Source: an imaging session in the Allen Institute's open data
# Dark surrounds and unearned rewards in upper motor cortex

A flash of light aimed at one neuron in this mouse's motor cortex doubled that cell's calcium signal and dimmed its neighbours out to about 200 µm. The dimming was found around nearly every target. Unexpectedly, it hardly depended on whether the target itself visibly responded.

Between two rounds of such flashes, the mouse was asked to earn water by activating a single chosen neuron. It won its first 65 trials in a row, yet it showed no sign of learning. Measurement noise did much of the work of fetching the water. The second of the two chosen neurons fired mostly once the water had arrived, as part of a widespread group of cells that was already bursting together before the task began. The session therefore shows what this circuit brought to the day's task: broad local suppression, and a ready-made pattern of activity tied to the animal's actions.

## The circuit and the experiment

Layer 2/3 of motor cortex combines sensory and thalamic input and passes it to the deeper cells that command movement. Its excitatory neurons connect sparsely with each other and densely with local inhibitory cells. In other mice, rewarding the activity of one of these neurons raises that activity within tens of trials and alters local connections (Daie and colleagues, bioRxiv, 2026).

This animal was a head-fixed male about nine months old. It had been water-restricted for five months, so it may well have met the task before. Its labelled neurons carried a calcium indicator, XCaMP-G, and a light-gated channel, ChRmine. The records do not say which cell types were labelled. The imaged plane lay 120 µm deep in primary motor cortex, near the top of layer 2/3, and was 0.83 mm wide. Responses below are percentages of a cell's resting fluorescence.

The session began with 19 minutes of stimulation. Every 0.63 s, a flash shorter than a tenth of a second was aimed at one of 90 cells, in random order. Then came 2.6 minutes of rest, two blocks of the task, and 21 more minutes of the same stimulation.

On each task trial a water spout withdrew and a tone sounded. While the chosen cell, the "conditioned neuron", was brighter than a threshold, the spout stepped toward the mouth, faster the brighter the cell. Six or seven steps within ten seconds brought it to the reward position, where a lick released water. One neuron controlled the spout for 35 trials. Another, 83 µm away, then controlled it for 49. The 90 targets were followed through the whole session, and 547 cells through the rest period and the second block.

## 1. Each stimulated spot is ringed by suppression

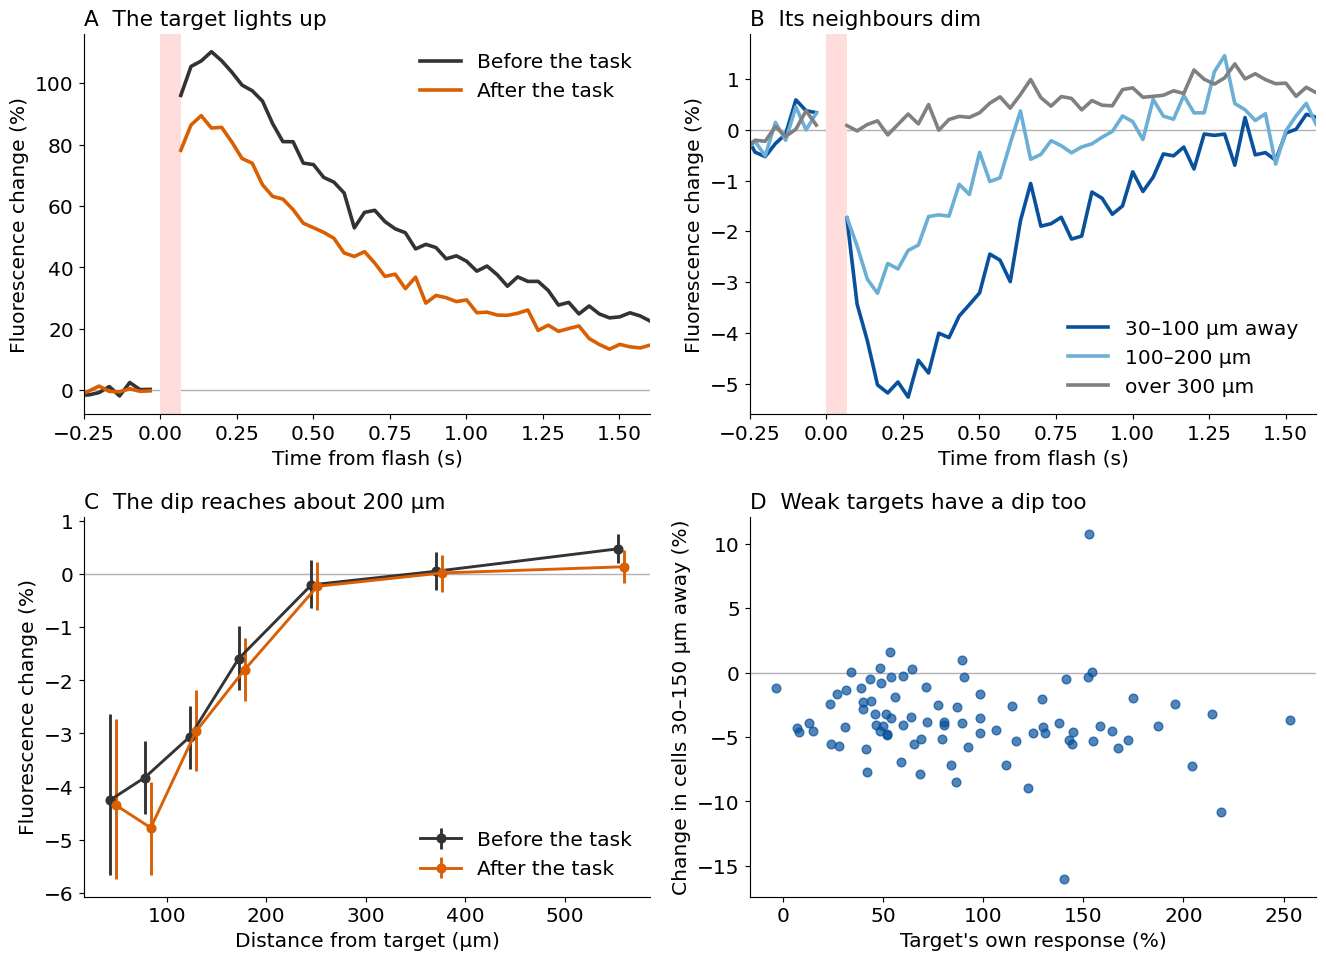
The flashes worked. Before the task, 87 of the 90 targets responded reliably, with an average rise of 102% over the first third of a second. The signal had fallen to half its peak by about 0.7 s. Within 30 µm of a target, about one cell in five lit up too, probably caught by the same light.

Cells 30–100 µm from the target dimmed by 4.0% (95% confidence interval 3.3–4.7%). Cells 100–200 µm away dimmed by 2.2%, and at 200–300 µm the effect had gone. The dip kept deepening after the light went off, reached about 5% at a quarter of a second, and was half recovered at a little over half a second. Of 86 targets with enough monitored neighbours, 79 dimmed them on average. None of a thousand random reassignments of the target positions gave a comparable dip. These signals include some glow from surrounding tissue, but cells with the least of it dimmed as much as the rest.

Beyond 30 µm, excitation was rare. Over both rounds, among 1,060 pairings of a target with a cell 30–150 µm away, 106 showed significant suppression and five showed excitation, where chance would give about five of each. Three of the excitatory pairings were nevertheless large and appeared in both rounds, with rises of 19–87%. All three spanned less than 60 µm and worked in one direction only. They could be strong synaptic connections, or the light could have caught a dendrite of the second cell. Cells that were active together in the task did not detectably influence each other more, once distance was allowed for.

A narrow excitatory centre with a suppressive surround is known from auditory and parietal cortex (Khoury, Ferrone and Runyan, Journal of Neuroscience, 2025). The usual explanation is that the target excites inhibitory interneurons, which then quieten everything within reach of their axons. Consistent with a loss of ongoing firing, the most active third of cells here dimmed by 5.1% and the least active third by 2.2%.

## 2. The surround barely depends on the target's own response

If the target's spikes caused the dip, stronger responses should cast deeper surrounds. They scarcely did. The weakest third of targets rose by 36% and dimmed cells 30–150 µm away by 3.3%. The strongest third rose by 157%, over four times as much, and dimmed them by 4.1%. The trend across targets was weak, with a rank correlation of about 0.2. Flash-to-flash variation in a target's response did not predict the dip.

Nine targets gave essentially no response in the second round, averaging under 1%. Their neighbours still dimmed by 4.0%, compared with 3.8% around all other targets. The nine were not necessarily silent. Seven had responded in the first round, and four were among the six brightest targets at rest, in which a nearly saturated indicator could hide spikes.

The surround therefore cannot safely be read as the influence of one neuron. My guess is that each flash also drives unseen elements, such as cells just above or below the plane, or inhibitory neurons that carry the light-gated channel. Alternatively, a few unseen spikes in the target might already recruit all the inhibition available. A physical effect of the light seems less likely, because the dip grows after the flash and is larger in active cells. No flashes were aimed at unlabelled tissue, however, so it is not excluded.

## 3. Target responses fade while their surrounds persist

Over seconds, the targets lost little. When chance brought the light back to the same cell within a second, the second flash added 78% of the usual response on top of the fading first one. It added 91% after one to two seconds, and 98% after two to five. Saturation of the indicator could produce this small shortfall as readily as adaptation of the cell.

Over the hour, the average target response fell from 102% to 79%, and 78 of the 90 targets weakened. Responses were already sliding within each round, by about a tenth. The cells kept their ranking, with a correlation of 0.94 between rounds. Drift of the tissue relative to the beam is one plausible cause. Desensitisation of the channel is another, since imaging light desensitises a different light-gated channel, though ChRmine may be less prone to this (Russell and colleagues, Neurophotonics, 2026).

The surround did not weaken. At 30–100 µm it was 4.0% before the task and 4.6% afterwards, and at 100–200 µm it was 2.2% and 2.3%. Changes in individual pairings did not repeat between independent halves of the flashes. There is thus no evidence of rewiring, although about 20 flashes per target would reveal only large changes. Inputs to the two conditioned neurons were not measured before the task.

## 4. The conditioned neurons did not need to burst to win

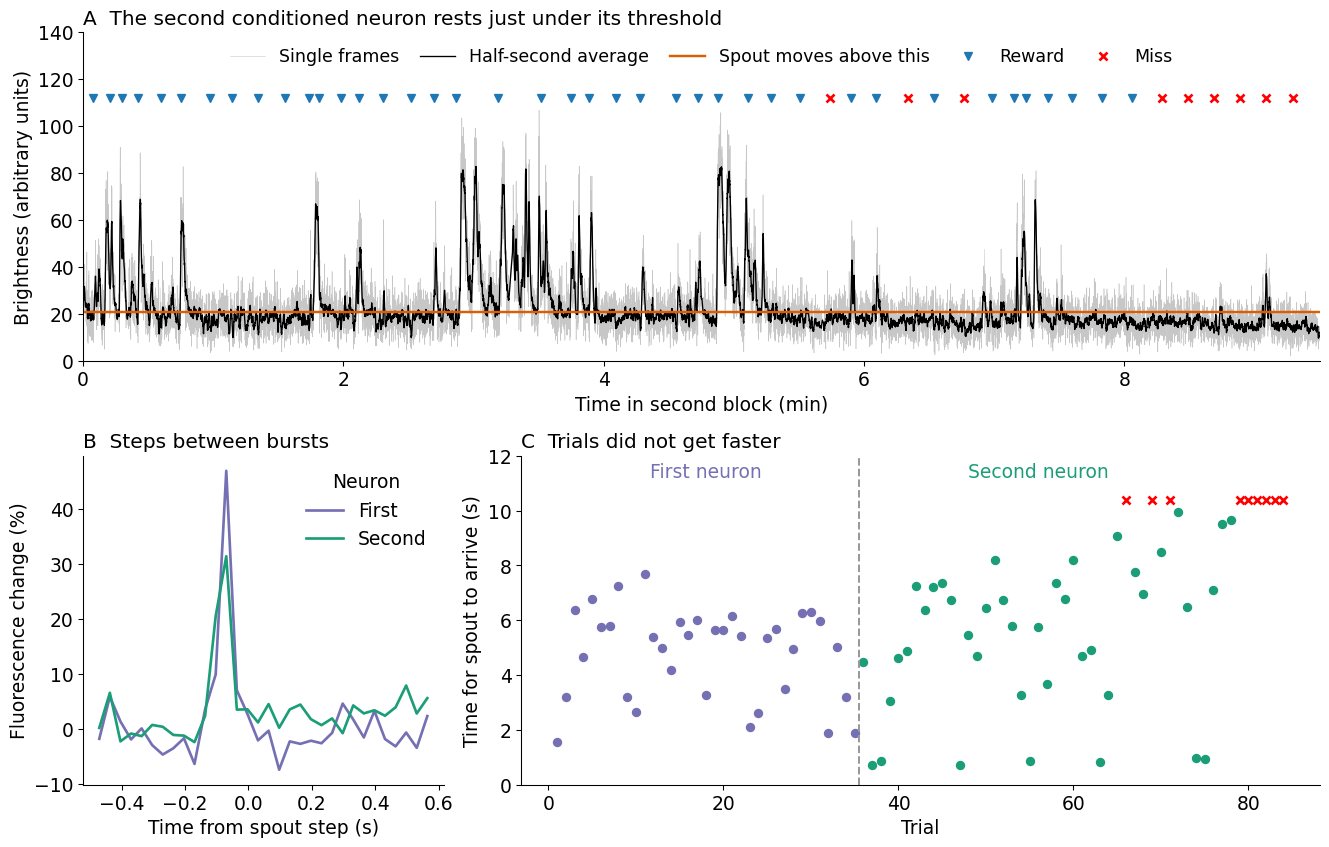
The mouse won all 35 trials with the first neuron and the first 30 with the second. Neither cell became more active during trials. With the first neuron, the spout took a median of 5.2 s to arrive in the first ten trials and 5.0 s in the last ten. With the second, trials grew slower and the cell's activity declined.

Both cells rested so close to their thresholds that about a quarter of image frames crossed them with no calcium burst under way. Such quiet periods supplied 61% of the spout's steps in the first block and 57% in the second. These steps followed a blip of brightness one or two frames long, under 70 ms, with none of the slow tail that spikes leave. That is the signature of photon noise. In the first block, quiet periods yielded one step per second, enough to finish a trial with seconds to spare.

Real bursts did help. On seven trials the second neuron roughly tripled its brightness at the start, and the spout arrived in about a second. Those trials were scattered through the block, and on four of them the cell was already active before the trial began.

Success then collapsed, with nine misses in the last 19 trials, including the final six. Between the first 30 trials and those last six, the second neuron's brightness between bursts fell by 15%, against 3% for the typical cell. The share of quiet frames above threshold fell from 32% to 14%. Quiet stepping slowed from 0.84 to 0.46 steps per second, too slow to beat the deadline. Bursts also became rarer, and the spout's sensitivity had been lowered by a tenth at trial 20. The fading could reflect less background firing or a small shift in focus.

The mouse collected all 40 rewards that became available in this block, typically within about 0.2 s, though it could have lost interest during the final misses. Why it did not learn is unknown. Water that came without bursts may have weakened the incentive. Yet the second neuron's threshold sat at its median brightness during rest, the same setting with which other mice did learn (Daie and colleagues). The blocks were also short, lasting 5.5 and 9.5 minutes.

## 5. Cells mark the start of a trial, but not the steps of the spout

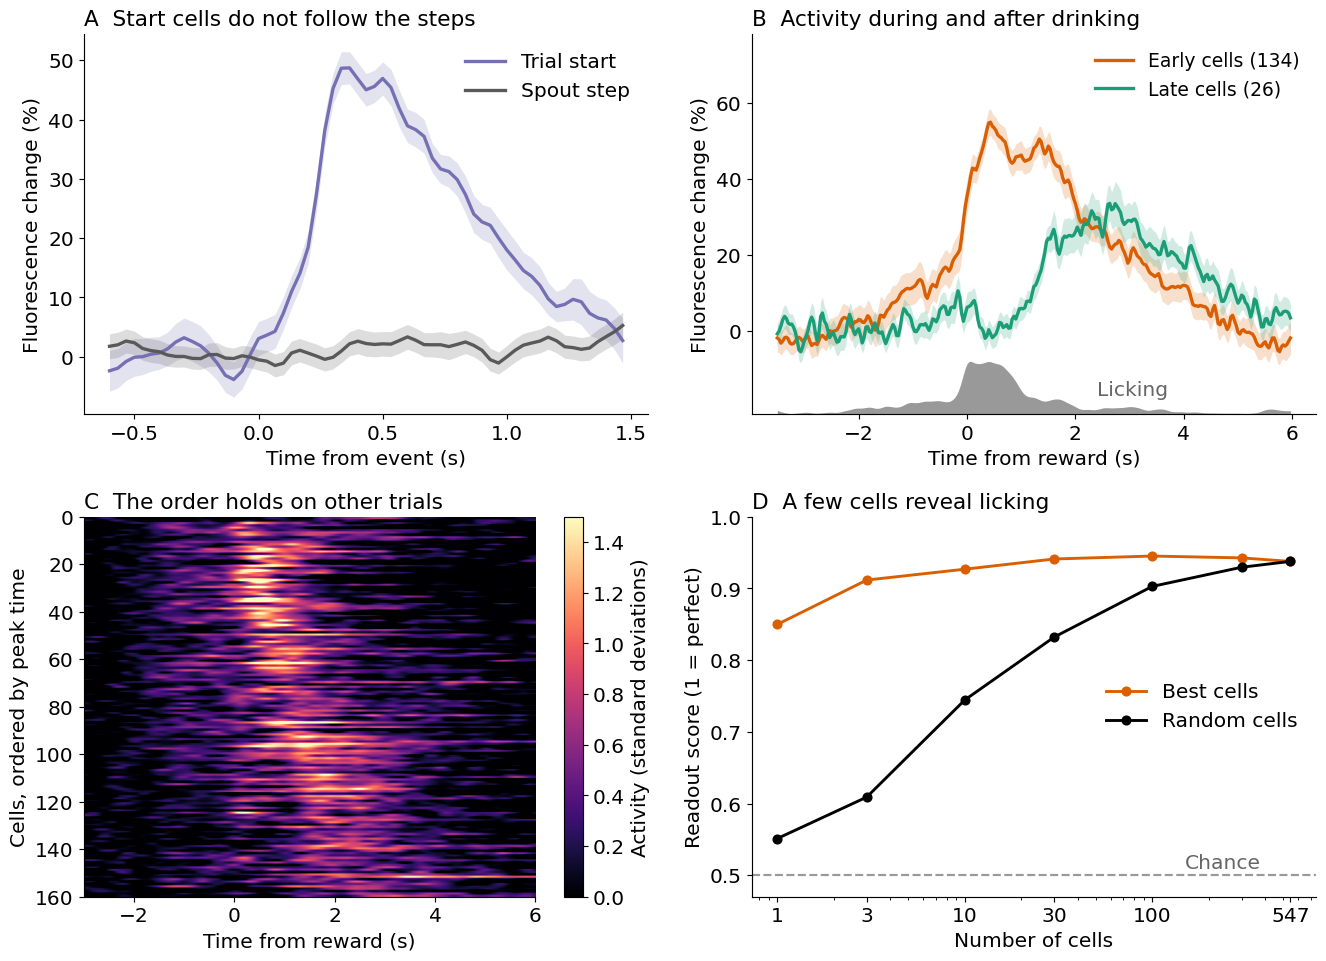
When the spout withdrew and the tone sounded, 73 of the 547 cells (13%) responded, where about three would be expected by chance. Together they rose by nearly 50% within about a third of a second and subsided over the next second. The response did not fade significantly over 49 trials. It was similar before hits and misses, averaging 39% and 34%, so the cortex still registered the trials that failed. These cells may be responding to the sound, to the retreating spout, or to a movement that either provokes.

The forward steps left no comparable trace. Across 133 steps that were well separated from licks and trial starts, no cell was reliably excited. The start cells changed by 0.4%, with a standard error of 1.7%.

The steps are the feedback meant to tell the animal that its neuron has done something useful. The tongue met the spout before it had fully arrived on 24 of 40 rewarded trials, but licks that fell short went unrecorded, so the mouse need not have been tracking the approach. If single steps are not relayed to these superficial cells, local synapses could find it harder to credit the right activity. A weak signal, or one in deeper layers, would have been missed.

## 6. A sequence of activity accompanies drinking and outlasts it

The most widespread activity came with the water. In the two seconds after reward, 134 cells (24%) were excited, typically by 35%, and 56 (10%) dimmed. Another 26 were excited only later. The early group began to rise before the water came and peaked at 0.5 s, during licking. The late group peaked at 2.7 s, by which time licking had fallen from 3.5 to 0.6 contacts per second.

Most of these 160 cells peaked between 0.4 and 2.6 s, and their order held on separate trials (rank correlation 0.63). The late group was still flat during the first second of drinking, so its timing is more than slow decay of the indicator. Only 14 of the 73 start cells also belonged to the early group, about the overlap expected by chance.

Water was not required. Sixteen bouts of licking away from any reward drove the early cells about two-thirds as strongly, with about half as many licks. The early cells therefore probably follow the act of licking or the movements that go with it. The late cells might follow swallowing or a shift of posture, but that is a guess.

A few cells were enough to tell when the mouse was licking. On a scale where 0.5 is chance and 1 is perfect, tested on held-out stretches of time, the best single cell scored 0.85 and the best three scored 0.91. Randomly chosen cells scored 0.74 in groups of ten and 0.90 in groups of a hundred. All 547 scored 0.94. The signal is thus concentrated in a minority of cells, which largely repeat one another.

Licking also shakes the brain, and image movement alone scored 0.82. However, the cells still scored 0.95 at moments with no measurable sideways displacement. After allowing for that movement, 111 cells remained excited by reward, and after removing all the background glow from surrounding tissue, 138 did. Only 30–40 cells still dimmed once movement was allowed for, so some of the dimming may be mechanical.

## 7. The same group bursts with no task, and the second conditioned neuron belongs to it

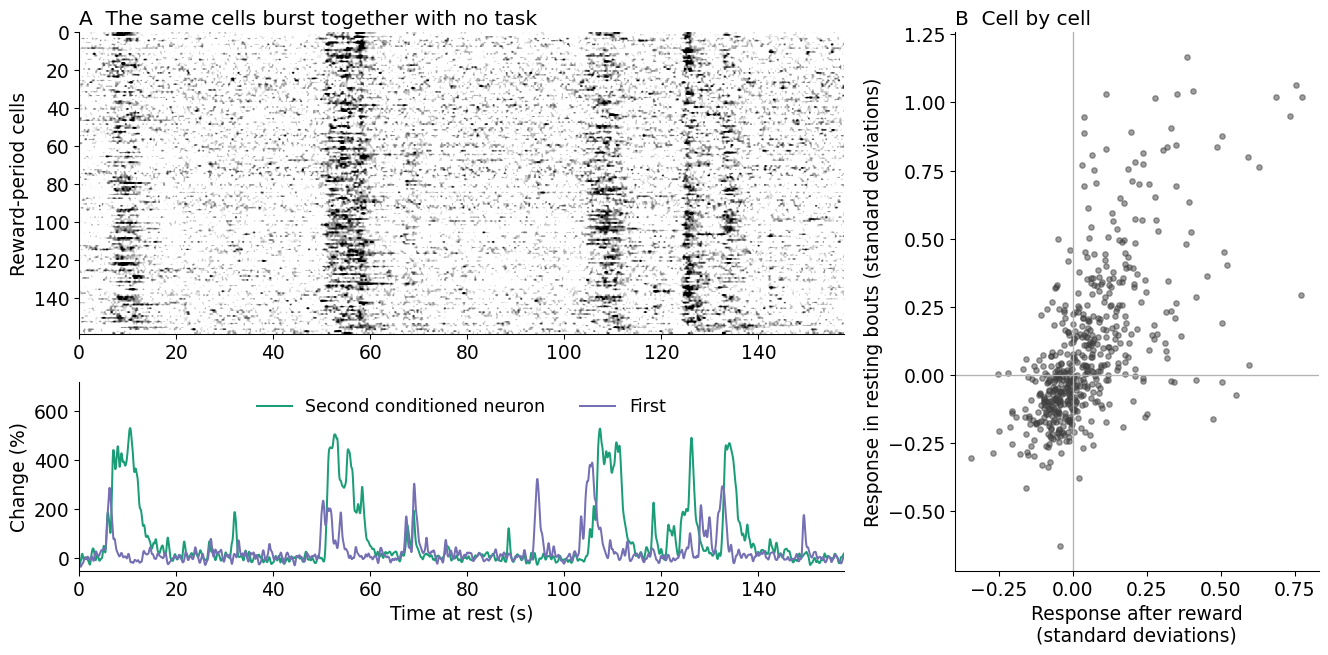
During the rest period, the cells that would later respond around reward were already firing together. They produced five bouts lasting 4–10 s, which filled 19% of the time. Across the population, a cell's response in resting bouts predicted its response after reward, with a correlation of 0.63. Among cells more than 100 µm apart, the pattern of which pairs fluctuated together was also similar at rest and in the task. That similarity was 0.47, compared with 0.62 between the two halves of the task block itself.

The second conditioned neuron was a prominent member. At rest it followed the group with a correlation of 0.83, rising by as much as 500%. In the task the link was looser, at 0.49, but cells more than 100 µm from it still predicted 42% of its variance. Its closest partners lay a median of 400 µm away, no nearer than other cells and well beyond the reach of the flashes' effects. Shared input from elsewhere is the simplest explanation. The first conditioned neuron behaved differently. It tended to fire as bouts began, leading the second by one to two seconds at rest and during the final round of stimulation, though hardly at all in the task.

The second neuron's timing made it a poor controller. It did respond to trial starts, by 50% on average, but it rose more after reward, when firing could no longer help. That rise averaged 79% and came from bursts after about half of the rewards. About three-quarters of its burst activity fell between the spout's arrival and the next trial, a share inflated because each new trial waited for the cell to fall quiet. Three times this stretched a pause of about 4 s to 12–19 s, and without those pauses the share was about 60%.

The cell could also change greatly without being in control. During the first block, when it had no effect on the spout, it spent 4% of the first 21 trials in large bursts and 34% of the last 14. In a conditioned neuron, such a rise could easily have been mistaken for learning.

The resting bouts are probably episodes of movement or arousal. No record of body movement or pupil size was available to test this, and the similarity between rest and task may simply mean that the mouse made similar movements in both.

## What this session suggests

In this one mouse, upper motor cortex showed two kinds of organisation. Local stimulation mainly suppressed, over about 200 µm. Natural activity joined cells across the whole field into a group that was active both at rest and around drinking. Earlier training may have shaped either.

A neuron picked for conditioning can come with a place in that group, and so with times at which it already tends to fire. Learning would presumably have to move that firing ahead of the reward. Here no such change appeared, and noise delivered much of the water.

